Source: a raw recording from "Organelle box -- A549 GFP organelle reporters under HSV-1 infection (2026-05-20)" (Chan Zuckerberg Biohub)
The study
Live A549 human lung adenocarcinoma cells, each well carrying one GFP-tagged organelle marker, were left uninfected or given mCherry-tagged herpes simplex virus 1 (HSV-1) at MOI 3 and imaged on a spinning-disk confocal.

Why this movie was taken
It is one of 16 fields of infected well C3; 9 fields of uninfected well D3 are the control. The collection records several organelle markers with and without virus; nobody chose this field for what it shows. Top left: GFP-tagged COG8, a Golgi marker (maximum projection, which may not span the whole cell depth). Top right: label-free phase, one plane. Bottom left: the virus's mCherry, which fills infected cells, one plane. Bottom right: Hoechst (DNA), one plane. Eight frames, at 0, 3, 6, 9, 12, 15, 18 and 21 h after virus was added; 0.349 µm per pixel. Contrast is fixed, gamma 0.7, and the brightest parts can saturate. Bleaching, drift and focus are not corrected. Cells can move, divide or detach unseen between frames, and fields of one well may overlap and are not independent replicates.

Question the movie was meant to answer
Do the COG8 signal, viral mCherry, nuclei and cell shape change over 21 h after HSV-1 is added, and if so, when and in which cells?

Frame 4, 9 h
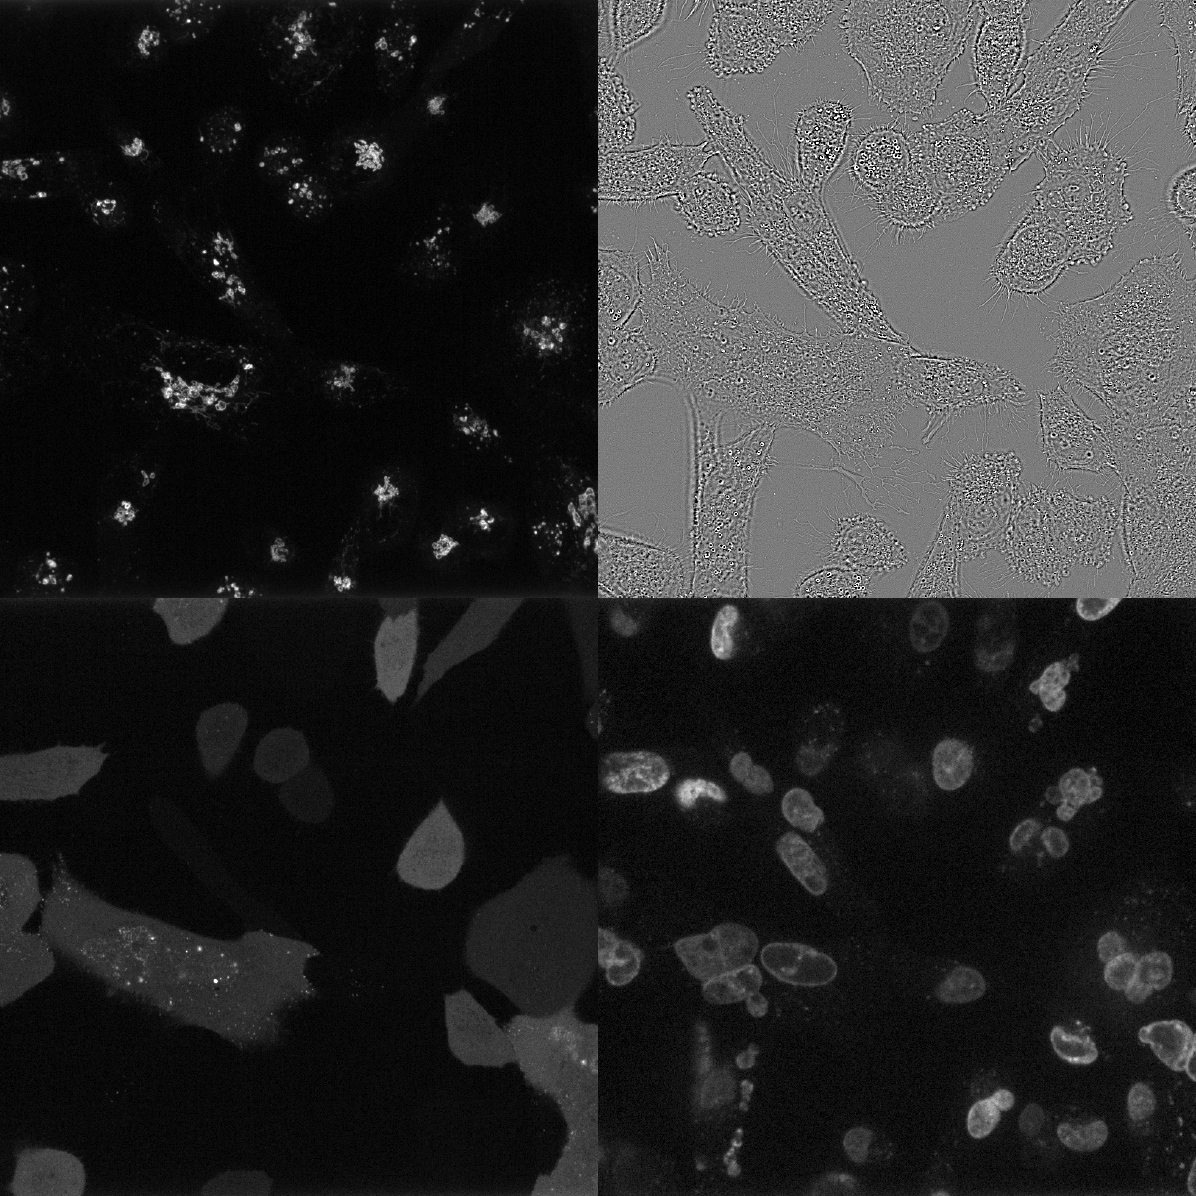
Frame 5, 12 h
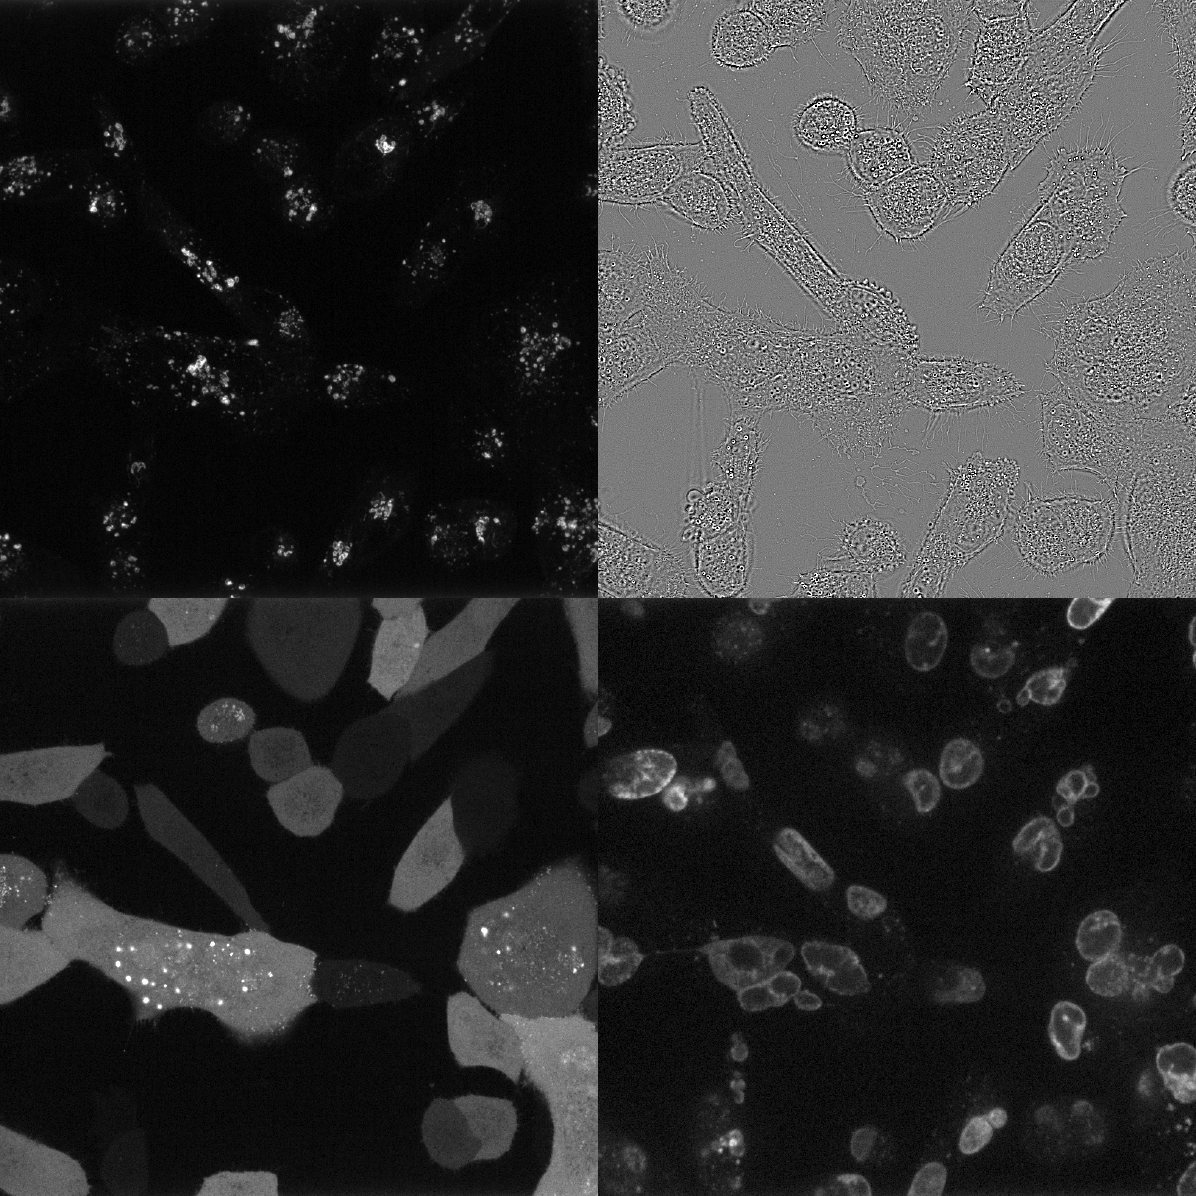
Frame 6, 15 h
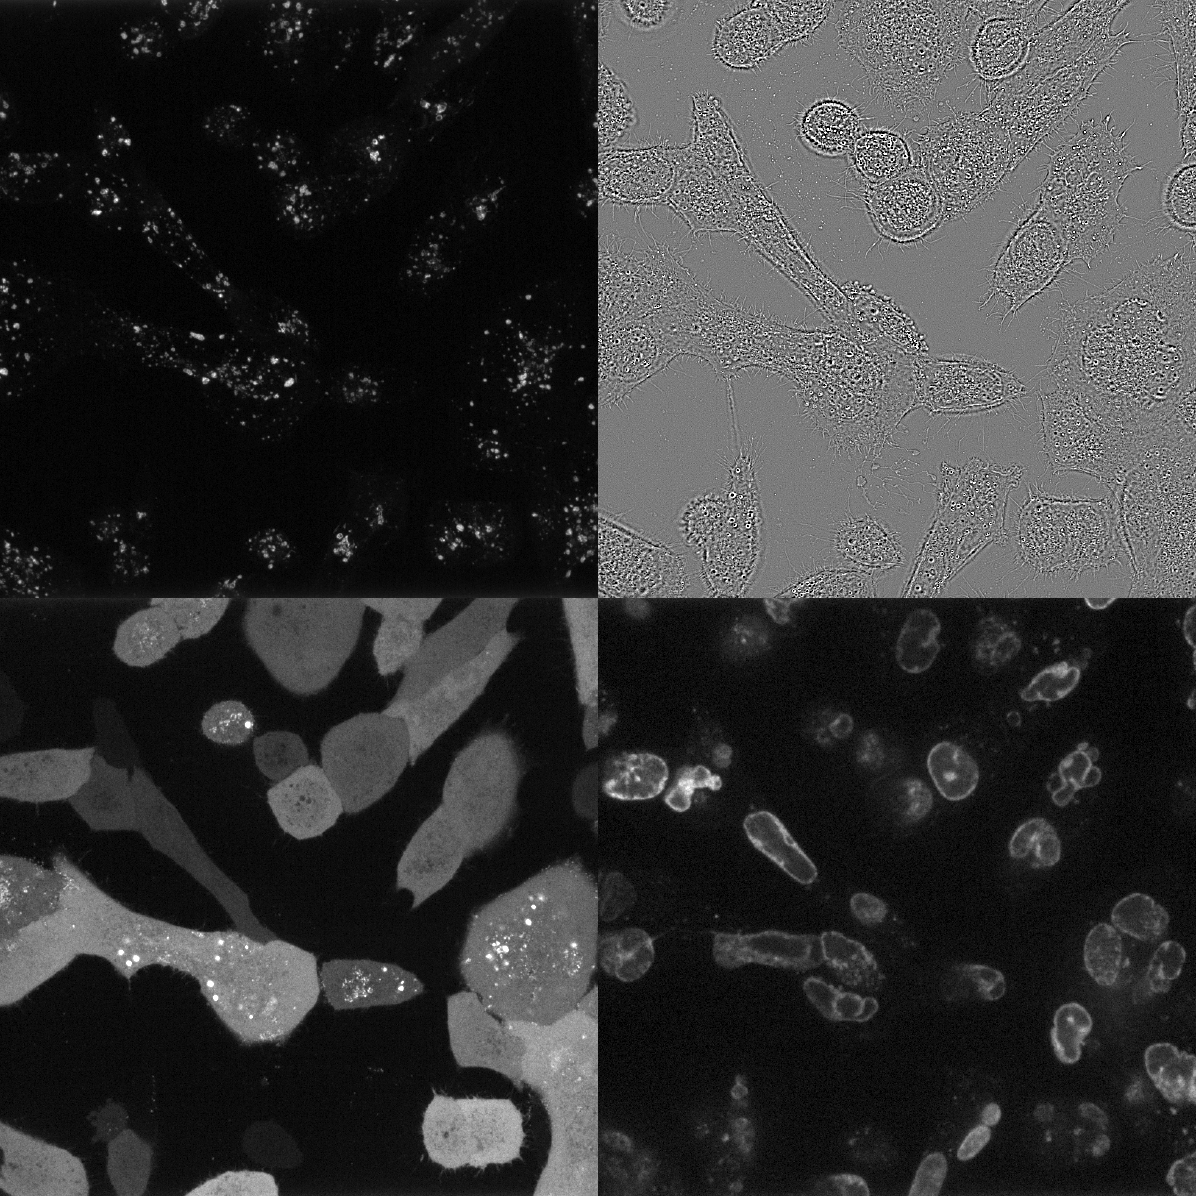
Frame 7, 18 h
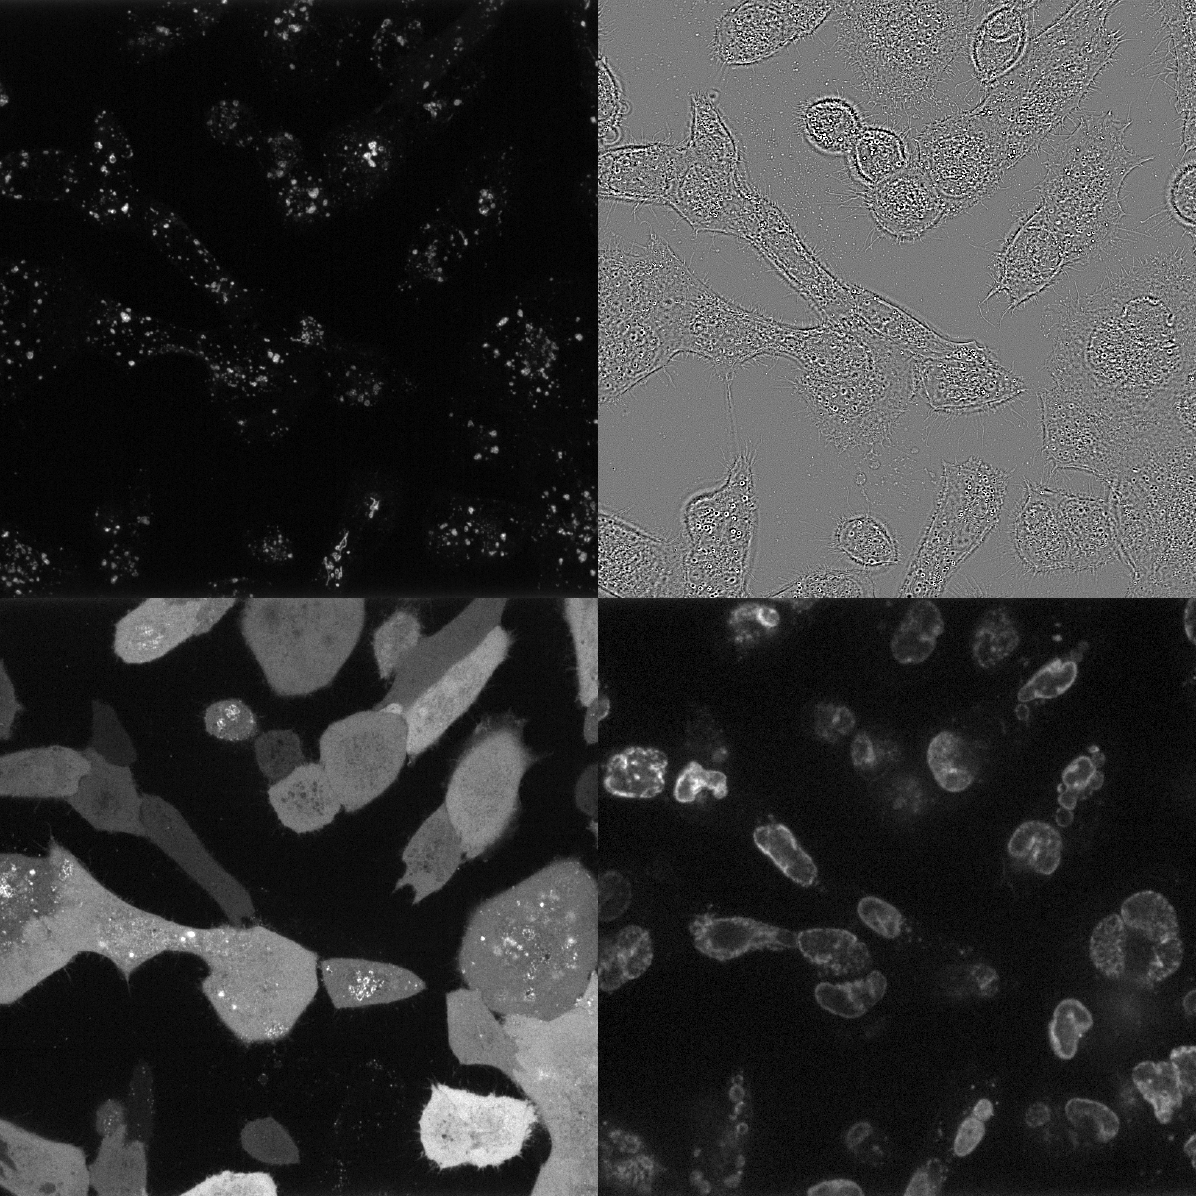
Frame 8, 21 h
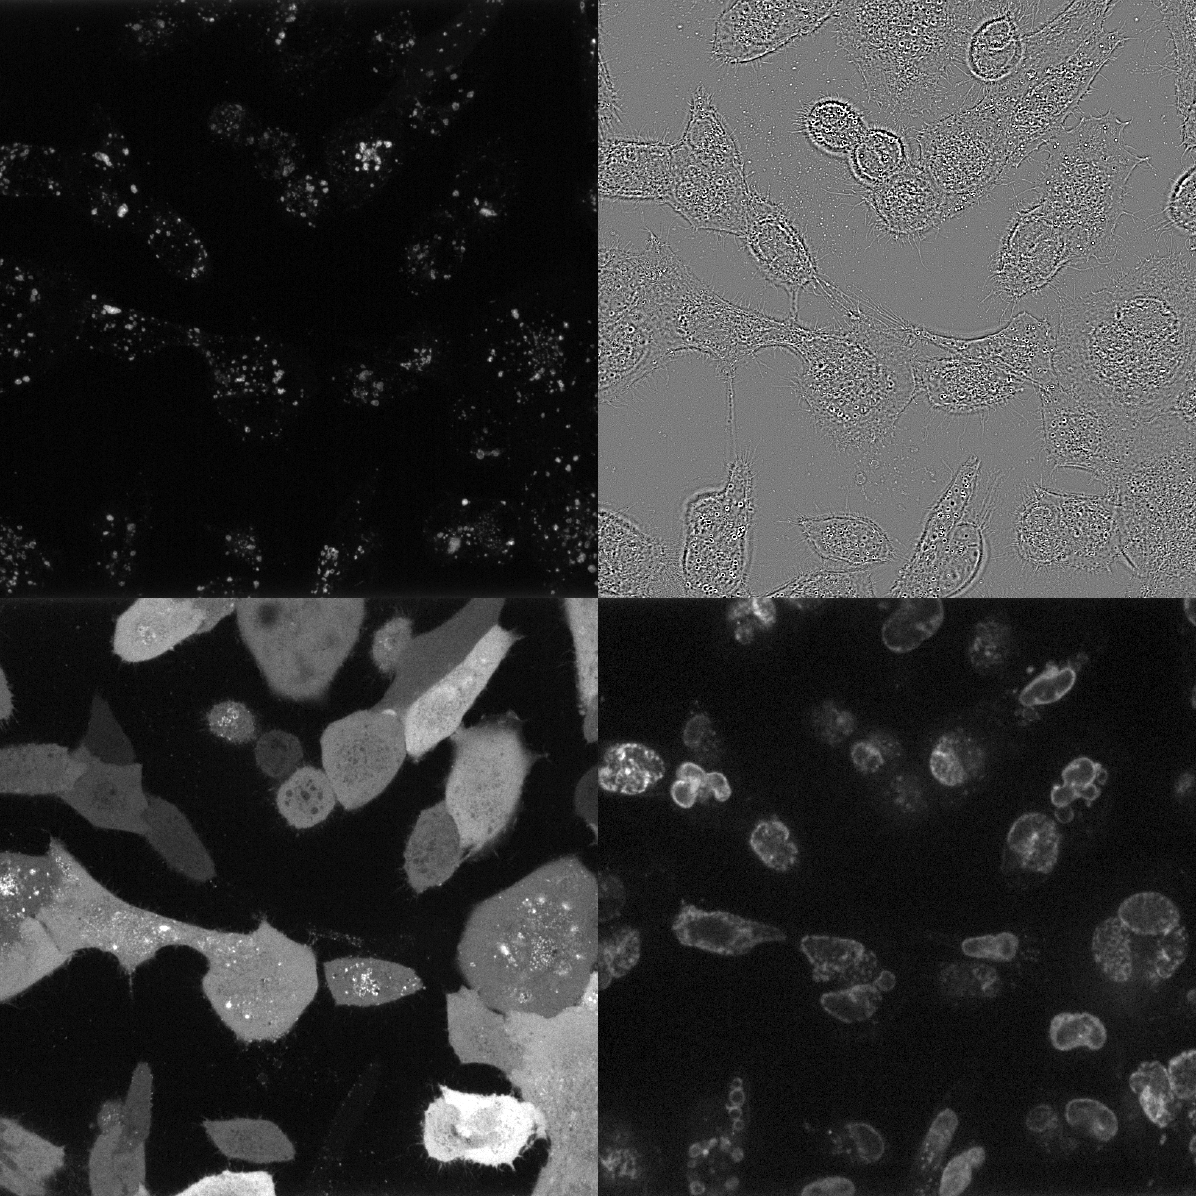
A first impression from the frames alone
Cells that light up late overtake those that light up early, with early starters levelling off at lower mCherry. Seen: the upper cell of the touching rounded pair leads slightly at 9 h, is overtaken by 12 h and stays dim to 21 h. The central-gap cell, among the first positives at 6 h, levels off while its late partner passes it. The elongated cell in the rounded group and the lower-right cell are dim at 12 h and among the brightest at 21 h. The notes treat one pair; the repetition suggests a broader inverse relation between onset and final level. Inference: early starters may reach cytopathic arrest, resource exhaustion or self-limiting host shutoff sooner. Late starters may come from spread inside a changed environment or have larger, healthier cell bodies. One-plane intensity also depends on cell shape, and high multinucleated areas are partial exceptions.

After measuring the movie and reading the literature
Late-lighting infected cells are not generally brighter
Some herpes-infected cells that start glowing late do end brighter than an early-starting neighbour, but among 89 tracked cells in four fields of one well, starting late did not predict a brighter finish; most cells rise quickly and then slow, at levels that differ widely from cell to cell.

First, what is missing. Separating amount from concentration needs z-integrated mCherry, and the mechanism needs genome counts, nascent protein or blocked spread. None can be run: mCherry is one slice and the data are one well.

The first reader noticed that some late-lighting herpes-infected cells finish brighter than early ones and suggested a general inverse relation. The examples are real. The upper cell of the touching pair leads at 9 h (89 against 45) and ends at 186 against 686. The central-gap cell is flat near 530 from 12 h while its partner climbs from 47 to 1120. The elongated cell goes from 94 to 1557. An uninfected field shows no mCherry. The lower-right example is two compartments at 12 h and one body at 15 h, so it is not a clean single cell.

The rule does not follow. In 23 cells here, onset does not predict final level (rho 0.03), and leaders at 9 h were overtaken about as often as not (79 against 72). Three of three other infected fields lean the other way (-0.36, -0.24, -0.30). Over 89 cells rho is -0.18 with an interval spanning zero, or -0.23, p 0.03, centred by field, fading without syncytial and doubtful cells. Touching pairs: 8 overtaken, 10 kept, 7 tied. Slice area times intensity shows no relation either (-0.08, n=55).

Early cells do level off: 40 of 48 rise under 10% from 18 to 21 h, against 9 of 25 late cells. Much of this is that they are older. But re-checking cell by cell counts against a single shared curve, which I first proposed. Only 48 of 77 cells rise under 20% between 6 and 9 h after onset, and later starters rise longer (rho 0.36, p 0.0013). They are also dimmer at 3 and 6 h after onset (-0.38, -0.30). Cells already lit at 6 h have uncertain onsets; dropping them weakens the effect (0.22, p 0.07), though a half-maximum clock keeps it (0.31, p 0.01). So the reader's idea that early cells slow sooner is not excluded. What fails is the consequence, that they end dimmer.

Could data handling make the pattern? The single plane could shift individual levels, especially in rounded cells. Gamma was undone; saturation matters only for the lower-right example. Hand choice of cells, 3 h frames and pair counts that share cells limit precision; a correlation below about 0.2 could be missed.

Published HSV-1 work already says onset is not always indicative of level though the two correlate (PMC5671993), and that early expressers mostly stay bright at high MOI (PMC5161387). The causes of the spread remain inference.

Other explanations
1. True inverse relation through early self-limitation. For: three touching pairs in the main field (late/early 3.68, 2.13, 3.59); early cells flatten at a somewhat younger age (rho 0.36). Against: the flattening does not leave them dimmer (rho 0.03 main, negative in 3 of 3 other fields). As a general rule about 4%. Earlier slowing without a lower final level stays open, about 40%.

2. Weak positive relation, early starters brighter and faster. For: field-centred rho -0.23, p 0.03; levels at equal age; leaders kept their lead in 119 v 60, 136 v 77 and 63 v 19 non-independent pairs in the other fields. Against: absent in the main field, fades without syncytia. About 45%, compatible with the best explanation.

3. Focal plane or cell shape makes the named differences. For: mCherry is one slice, and the dim upper cell is rounded. Against: the central-gap partner rises over 20-fold from 12 to 21 h while its neighbour in the same plane is flat; slice area times intensity gives no relation either. True z-integration cannot be run. About 15% as main cause in the named pairs.

4. Late starters are second-round spread infection. Not testable here. About 5% as cause of overtaking.

5. Saturation, display or bleaching. Contrast is fixed and neighbours in the same frame diverge; only the lower-right example is partly saturated. About 2%.

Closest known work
Nearest, PMC5671993 (opened): HSV-1 with CMV-driven mCherry in Vero cells. It states that onset is not always indicative of expression level but the two correlate (its Supplementary Figure 3, not viewable here). Same: weak onset-level link. Differs: Vero cells, MOI 5-20. The weak trend in my other three fields agrees in direction if their correlation means earlier is brighter.

PMC5161387 (opened): Vero, CMV-mCherry, 18 h. Early expressers stay bright; at MOI 100 under 10% switch between lowest and highest groups from 4 to 16 h, less clear at MOI 10; fluorescence correlates with number of replicating genomes; cells leaving the focal plane may explain some switches. Differs: here, A549 at MOI 3, 9 h rank predicts 21 h rank poorly (rho -0.01 to 0.53 by field).

PMC5676043 (opened): H1299; lag, slope and total per cell over 12 h, highly variable. Passages read give no lag-to-total correlation.

PMC10901367 (opened): HSV-1 in drops; first-reporter time weakly predicts late-reporter time (R2 about 0.22). Not about plateau.

PMC4713429 (opened): vesicular stomatitis virus; delay, growth rate, rise time and maximum per cell, correlations left for later.

Left as new: only the A549, MOI 3, 21 h setting and the unconfirmed hint that later starters rise for longer.

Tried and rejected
- Withdrawn after re-checking: that every cell follows one age curve and plateaus at about 6 h. 29 of 77 cells still rise 20% or more between 6 and 9 h after onset, and later starters rise longer.
- Automatic watershed merged touching cells; used only to guide hand placement.
- Disk radius 5, 9, 13 px, percentile and threshold changes did not change the conclusion; one other field reaches nominal p 0.02-0.04, in the negative direction, in some settings.
- Excluding 15 syncytial, saturated or doubtful cells: main rho 0.16, p 0.5.
- One track dropped (other2 aa), one time point removed (other3 y, 15 h): the disk missed the cell.
- Slice area times intensity: some flood regions are too small (for example main P and R), so only a rough check.
- Not possible: z-integrated mCherry, nascent protein, genome counts, neutralising antibody. The other 12 infected fields were not offered.
- Searches: checks. No paper proposing that late starters end brighter was found.

